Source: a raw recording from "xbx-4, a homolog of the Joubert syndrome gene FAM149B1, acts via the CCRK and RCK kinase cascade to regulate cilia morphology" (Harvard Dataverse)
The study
The authors film GFP-tagged XBX-4 in sensory cilia of live C. elegans, in wild type and in dyf-18 mutants (DYF-18 is the worm CCRK kinase), to make kymographs and measure particle velocities. Amphid, phasmid and AWA cilia were recorded.

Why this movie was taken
It is one of several wild-type recordings of phasmid cilia, in the tail. All deposited recordings are included, both those used for kymographs and those filed as not moving or discarded; which group this one belongs to is not stated. Grey is XBX-4::GFP, expressed from the xbx-4 promoter (promoter and tag order inferred from the file name). Dendrites and tissue autofluorescence may also appear. Single plane, one channel (488 nm), 512 x 512 px at 0.133 µm per pixel; 254 frames, 0.301 s apart, 0 to 76.1 s. No stimulus is recorded; age, immobilisation and body orientation are unknown. Lightly smoothed, fixed contrast with gamma 0.5, so bright spots may clip; no bleach correction. The stack was probably motion-aligned, so shifting black edges and whole-image jumps or rotations can be artefacts. Signal outside the focal plane is missed.

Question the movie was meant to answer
Where is XBX-4::GFP in wild-type phasmid cilia, and does any of the signal move along them over about 76 s or does it stay in place?

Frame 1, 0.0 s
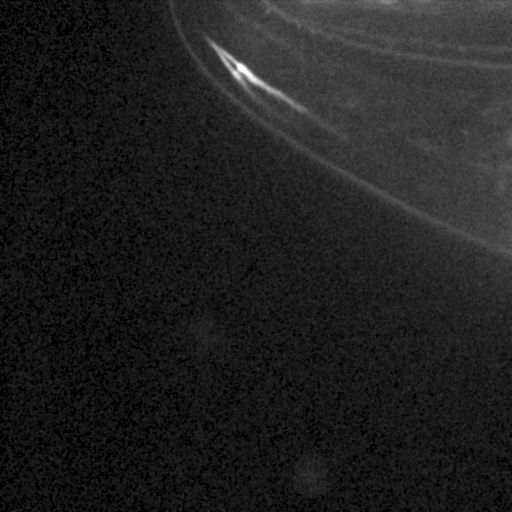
This is one phasmid of the worm's tail, where the sensory neurons PHA and PHB normally each send a dendrite backward, ending in a single cilium in a shared channel opening through the cuticle. In C. elegans cilia, kinesin-II and OSM-3 carry intraflagellar transport (IFT) trains outward at roughly 0.5 to 1.3 µm/s, and dynein returns them. XBX-4 and the kinase DYF-18 are both linked to cilium structure; the movie asks whether XBX-4 rides such trains, diffuses, or sits anchored.

XBX-4::GFP already fills two slender processes that converge to a point near the body surface, as expected for PHA and PHB cilia entering one channel. Each brightens into a swelling about 6 µm from that point, probably the ciliary base and dendrite ending. From the brighter swelling a strong process runs another 10 µm or so before fading, probably the distal dendrite, so XBX-4 is apparently not confined to cilia. The partner's process is fainter, through lower expression or because it lies out of focus. Without a base or transition-zone marker, these boundaries are inferred. The cuticle outline and internal tissue are probably autofluorescent.

One frame cannot reveal transport; at IFT speeds, a particle would cross 6 µm in about 5 to 12 s.

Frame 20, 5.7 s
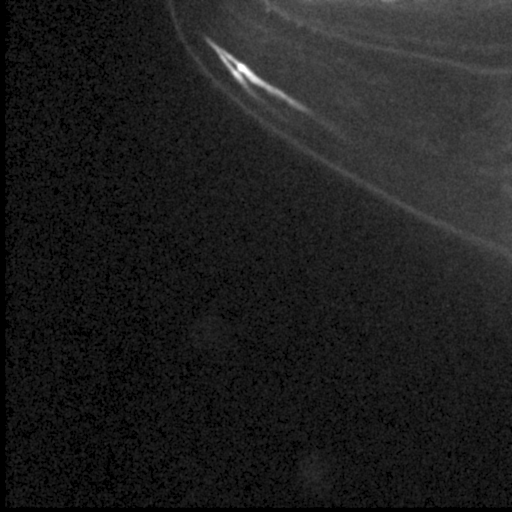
The two neurons hold their XBX-4::GFP in a steady arrangement: over 5.7 s both cilia stay filled to the tip, the swelling at the presumed base of the brighter one remains the strongest point, and the dendrite behind it keeps its length. A large pool therefore persists near the base. In phasmid neurons, kinesins, dynein and tubulin gather in a freely diffusing pool just behind the cilium before trains capture them (PMC11043347); XBX-4 could wait there too, or could be bound.

No discrete spot can be followed along either cilium, although a train at IFT speed could have crossed about 3 to 7 µm. This is a short test, and it does not exclude transport: trains entering and leaving at equal rates would keep the pattern constant, and weak particles could be lost in the bright or clipped signal.

The partner's process behind its swelling stays faint and reaches no farther. Lines in the deeper tissue shift by only a few tenths of a micrometre, probably through a slight movement of the tail or change of focus.

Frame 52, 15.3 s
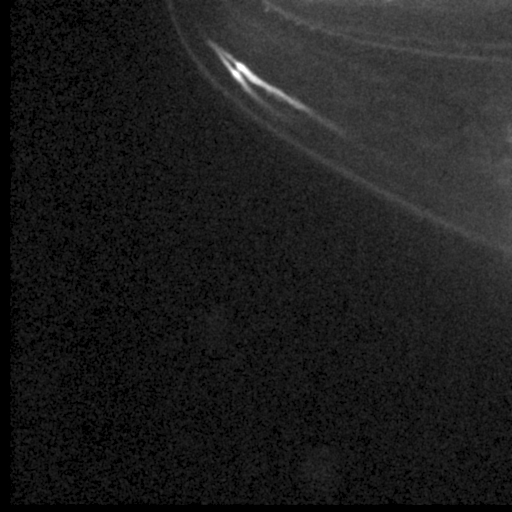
The tail probably tips through the focal plane in one quick step, without the neurons redistributing their XBX-4::GFP. Within about 1 s, between 14.7 and 15.7 s, the partner's swelling brightens by almost half, the dendrite beyond the strong stretch more than doubles over about 6 µm, and the brighter cilium dims by about 40%, its partner's less. Carrying protein along that stretch so fast would need about 6 µm/s, well above known IFT speeds, and would not explain both neurons changing together. The deeper tissue had drifted gradually by up to about 1 µm beforehand, as slow movement of the tail would produce.

The partner's earlier faintness therefore came at least partly from focus rather than low expression. Its swelling lies about as far from the tip as its neighbour's, supporting two similarly placed ciliary bases, each holding an XBX-4 pool.

Before the step, between 5.7 and 14.7 s, faint fluctuations in the partner's cilium shift from base toward tip at about 0.8 to 0.9 µm/s, within the IFT range. This is a first hint of outward transport, but the interval is short and no single particle stands out.

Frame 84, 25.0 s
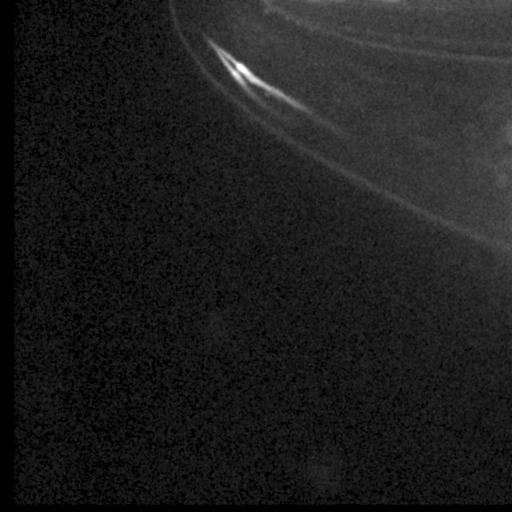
The two neurons keep XBX-4::GFP concentrated at the presumed ciliary bases while the tail tips back through the focal plane. The return comes mainly between about 17.5 and 20 s: both cilia brighten again, the far stretch of the brighter dendrite fades to its former level, and the joined cilia can be traced about 0.4 µm farther out. The partner's swelling dims more gradually, until 25 s. This reversal supports focus as the cause. Bleaching may add to the dimming but cannot brighten the cilia, and ciliary growth is not needed. The visible cilium length is therefore a minimum that varies with focus. A small side bump is now emerging on the brighter dendrite.

Both swellings keep their distance from each other and their place along the processes, as expected for a basal pool that persists.

Once focus settles, from about 20 to 25 s, fluctuations in the partner's cilium again shift from base to tip, at about 0.6 µm/s. That fits XBX-4 riding outward trains at about the speed of IFT in the middle segment of other C. elegans cilia, where DYF-11 moves at 0.74 µm/s (PMC2268012).

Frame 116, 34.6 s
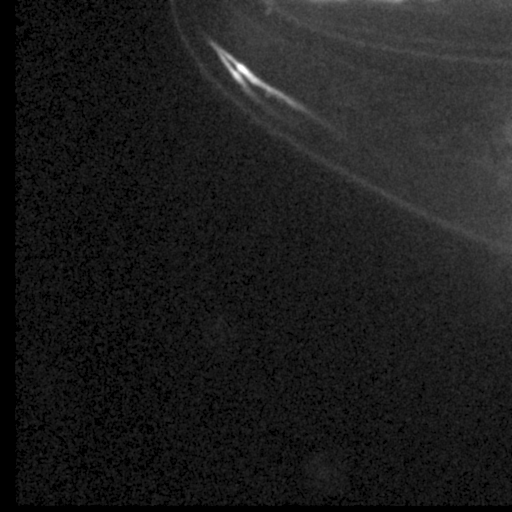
The two neurons keep their XBX-4::GFP pools at the presumed ciliary bases, and the focus is now fairly steady. The outer end of the joined cilia stays within about 0.2 µm of its earlier place, so the cilia are neither shortening nor emptying. The partner's swelling and the far stretch of the brighter dendrite fade slowly with the surrounding tissue, as bleaching would produce, perhaps with some slow drift in depth.

A small side bump on the brighter dendrite, about 5 µm behind its swelling, was already faintly present and is now clearer in the same place. It could be a small dendritic projection or a stationary deposit of XBX-4; its lack of displacement argues against sustained transport of this spot.

In the brighter neuron's cilium, faint fluctuations creep from base to tip at about 0.4 µm/s, while those in the partner's are too weak to judge here. The steady swellings and moving fluctuations are compatible: a large basal pool can persist while a small fraction leaves along the cilium. No single particle is distinct enough to follow with confidence.

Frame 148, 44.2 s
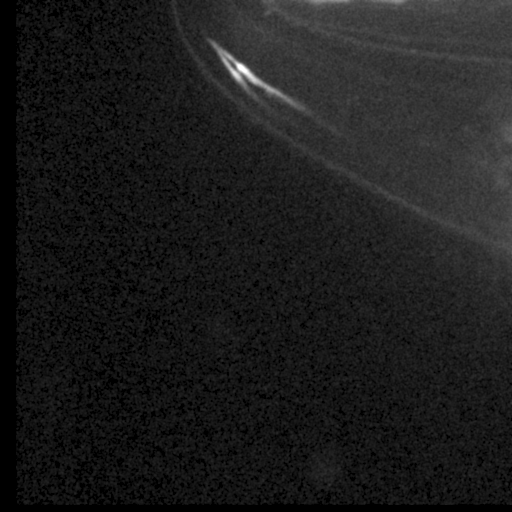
The two neurons still hold their XBX-4::GFP at the presumed ciliary bases, with both swellings in the same places along their processes after 44 s. The joined cilia keep the same visible length, while the far stretch of the brighter dendrite continues to fade slowly. The tissue autofluorescence is also falling, so bleaching explains part of this. The brighter cilium keeps its brightness, however, so bleaching alone would not; slow drift through focus, or a supply of unbleached XBX-4 to the cilium, could offset it.

The side bump on the brighter dendrite keeps its place and nearly its average contrast, and no spot leaves it in either direction. The strong part of that dendrite still ends about 10 µm behind the swelling. This could be where the dendrite bends out of the focal plane or where its XBX-4 level really falls; one plane cannot separate these.

Faint fluctuations again move toward the tip in both cilia, at roughly 0.65 µm/s in the partner's and 1 µm/s in the brighter one, within the range of outward IFT. They are weak, and no single particle stands out. A steady overall pattern shows that the pool persists, not that its individual molecules are immobile.

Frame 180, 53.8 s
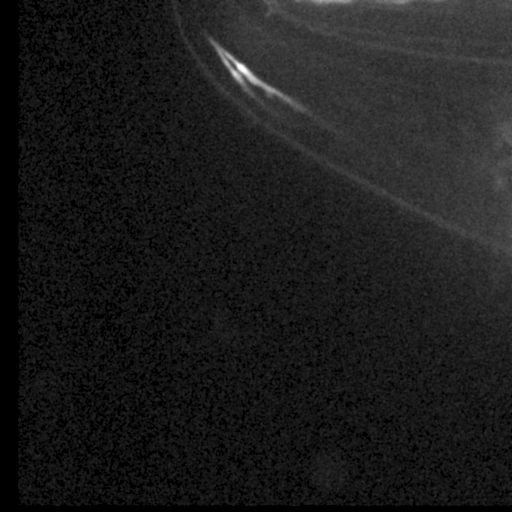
The two neurons keep their XBX-4::GFP pools at the presumed ciliary bases. The side bump on the brighter dendrite shows as a short spur pointing toward the partner's process, still about 5 µm behind the swelling. Its fixed place favours a small dendritic projection or a stationary XBX-4 deposit over a travelling particle.

The joined cilia end at the same outer point. The partner's swelling and both dendrites continue to fade slowly, probably through bleaching with some drift in depth, while the brighter cilium holds its level.

In the partner's cilium, fluctuations move from base to tip at about 0.6 to 0.7 µm/s; one faint streak leaves the base region at about 49 s and has advanced nearly 3 µm by the end of this interval. The brighter cilium shows weaker signs of movement, both outward at about 0.5 µm/s and inward at about 0.9 µm/s. Inward movement would suit return by dynein, but the evidence is slight. XBX-4 is probably passing along these cilia in small amounts over a larger standing pool.

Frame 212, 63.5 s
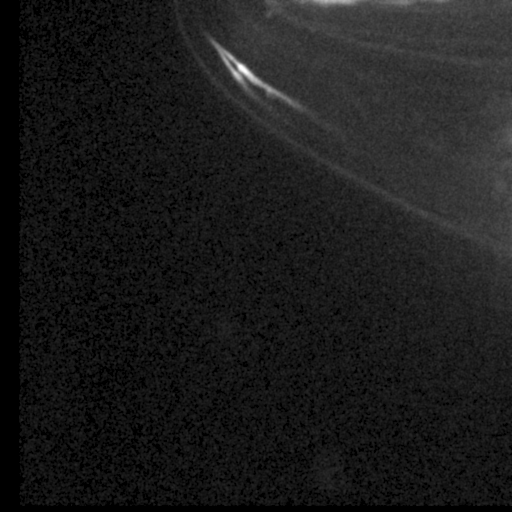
The partner neuron is now probably sending XBX-4::GFP outward along its cilium. Signal fluctuations there shift from base to tip at about 0.6 µm/s; one faint streak starts near the base at about 57 s and reaches the outer cilium by 62 to 63 s, at about 0.75 µm/s. These are IFT speeds, and random rearrangements of the same signal do not produce so consistent a direction. The brighter cilium shows no clear direction here, perhaps because overlapping particles and a stronger standing signal hide it.

Both basal pools keep their places, and the joined cilia remain filled to nearly the same outer point. The pools are losing signal, however: the partner's swelling fades by about a tenth over these 10 s, and the clipped core of the brighter one shrinks. Surrounding tissue fades too, so bleaching explains at least part of it.

The side spur stays about 5 µm behind the brighter swelling, supporting a fixed feature. The strong dendrite stretch and the faint stretch beyond it both dim slightly, and no packet of XBX-4 is seen passing from one to the other.

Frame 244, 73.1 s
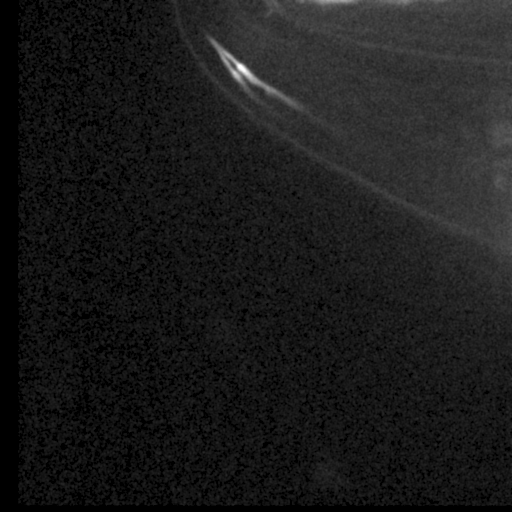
The partner neuron carries XBX-4::GFP outward along its cilium, most clearly in this interval. A faint bright streak leaves the base region at about 64.6 s and crosses roughly 4 µm to the outer cilium by about 72 s, at about 0.55 µm/s, followed by a darker gap moving the same way. Such directed movement fits IFT trains, probably with kinesin-II and OSM-3 working together, better than diffusion or tail motion: the swellings stay in place and the cuticle shows no such drift. The brighter cilium gives only a weak hint of movement.

The basal pools remain at their sites but continue to fade slowly, as does the brighter dendrite. The spur on that dendrite flattens, and the outer end of the joined cilia stays within about 0.2 µm of its place, so only small focus changes are needed.

Over 73 s, XBX-4 thus occupies the cilia, their presumed bases and probably the distal dendrites in a lasting pattern, over which a small moving fraction passes. Binding near the base could maintain the pool, but so could rapid exchange at a steady level; photobleaching one region and watching recovery would separate them.

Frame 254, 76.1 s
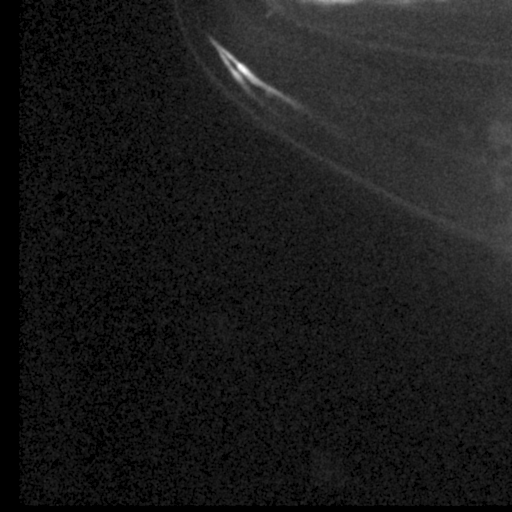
The two neurons end the movie with XBX-4::GFP still concentrated at the presumed ciliary bases. Over these last 3 s both swellings stay in place, the outer end of the joined cilia flickers by only about 0.1 to 0.2 µm, and the partner's process stays faint behind its swelling. There is no sign of ciliary shortening or of XBX-4 leaving the tip.

Three seconds allow a train at about 0.6 µm/s to cover less than 2 µm, too little to judge transport on their own. The outward streaks already seen in the partner's cilium carry the evidence.

For this wild-type phasmid, then, XBX-4 occupies the cilia, their presumed bases and probably the distal dendrites in a lasting pattern, while a small fraction moves from base to tip at IFT-like speed, clearly in one cilium and weakly in the other. Return movement is not established. How the large remaining pool is held, by anchoring or by constant exchange, stays open.

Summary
In a phasmid, PHA and PHB each extend a dendrite ending in a cilium, and the two cilia share one channel to the outside. Both neurons appear to hold XBX-4::GFP along the cilium, most strongly in a swelling about 6 µm from the visible tip, probably the ciliary base and the compartment just behind it. From the brighter swelling, XBX-4 also fills about 10 µm of probable distal dendrite, then continues more faintly. This pattern lasts from 0 to 76.1 s.

Over this standing pattern, a small fraction of XBX-4 moves from base to tip. In the partner's cilium, faint streaks travel at about 0.6 µm/s, most clearly from 57 to 63 s and from 65 to 72 s; the brighter cilium shows the same direction more weakly.

The largest change is one of focus: at about 15 s the tail tips through the focal plane, dimming the cilia and brightening the partner's swelling and the far dendrite, and it has tipped back by 20 s. Afterwards the visible cilium length is constant. The partner's swelling falls by about a third from 25 s, and the brighter dendrite by nearly half, while the brighter cilium holds its level. Bleaching and slow focus drift probably combine.

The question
The movie answers location well: XBX-4::GFP lies in both cilia, is strongest at their presumed bases, and extends into probable dendrites. Without a base or transition-zone marker, those boundaries are inferred.

It answers movement partly. Most of the signal stays in place, but some moves. Comparing all frames, fluctuations in the partner's cilium shift tipward at about 0.6 µm/s from 20 s onward, well above what shuffled data give, while neither the dendrites nor the cuticle show this. The brighter cilium gives a weaker signal at about 0.5 µm/s. Two other wild-type recordings (Phasmid-wt_206 and Phasmid-wt_221) show tipward movement at about 0.65 to 1 µm/s. These speeds suit IFT; DYF-11, an IFT protein, moves at 0.74 µm/s in middle segments and 1.15 µm/s in distal segments of amphid cilia (PMC2268012). Return movement is not established: a few weak inward signs appear only in the brighter cilium, and fast or weak trains could be missed.

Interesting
1. XBX-4 probably rides outward IFT trains, at least part of the time. The direction and speed are fairly secure in the partner's cilium, but no IFT marker shows that trains carry it. Filming XBX-4 together with a tagged IFT protein, and with either kinesin removed, would test this.

2. Both neurons have a brighter basal swelling. IFT motors and tubulin form a diffusing pool just behind phasmid cilia before trains capture them (PMC11043347), so XBX-4 may wait there too. Alternatively the compartment is simply thicker. A soluble red filler would correct for volume, a transition-zone marker would place the swelling, and photobleaching would measure exchange.

3. The brighter dendrite carries a side spur about 5 µm behind its swelling, emerging by 25 s and staying in the same place. It could be a small projection, a stationary XBX-4 deposit or an overlapping structure. I am fairly sure it is fixed, but unsure what it is. A membrane marker and z-stacks in several worms would separate these.

4. XBX-4 signal in that dendrite falls about 10 µm behind the swelling. The drop could mark a real distal pool, perhaps protein awaiting ciliary entry, or the dendrite leaving focus. Confidence is low, because the far stretch strengthens at 15 to 19 s. A z-stack with a dendrite filler, and endogenously tagged XBX-4 to check expression level, would test it.

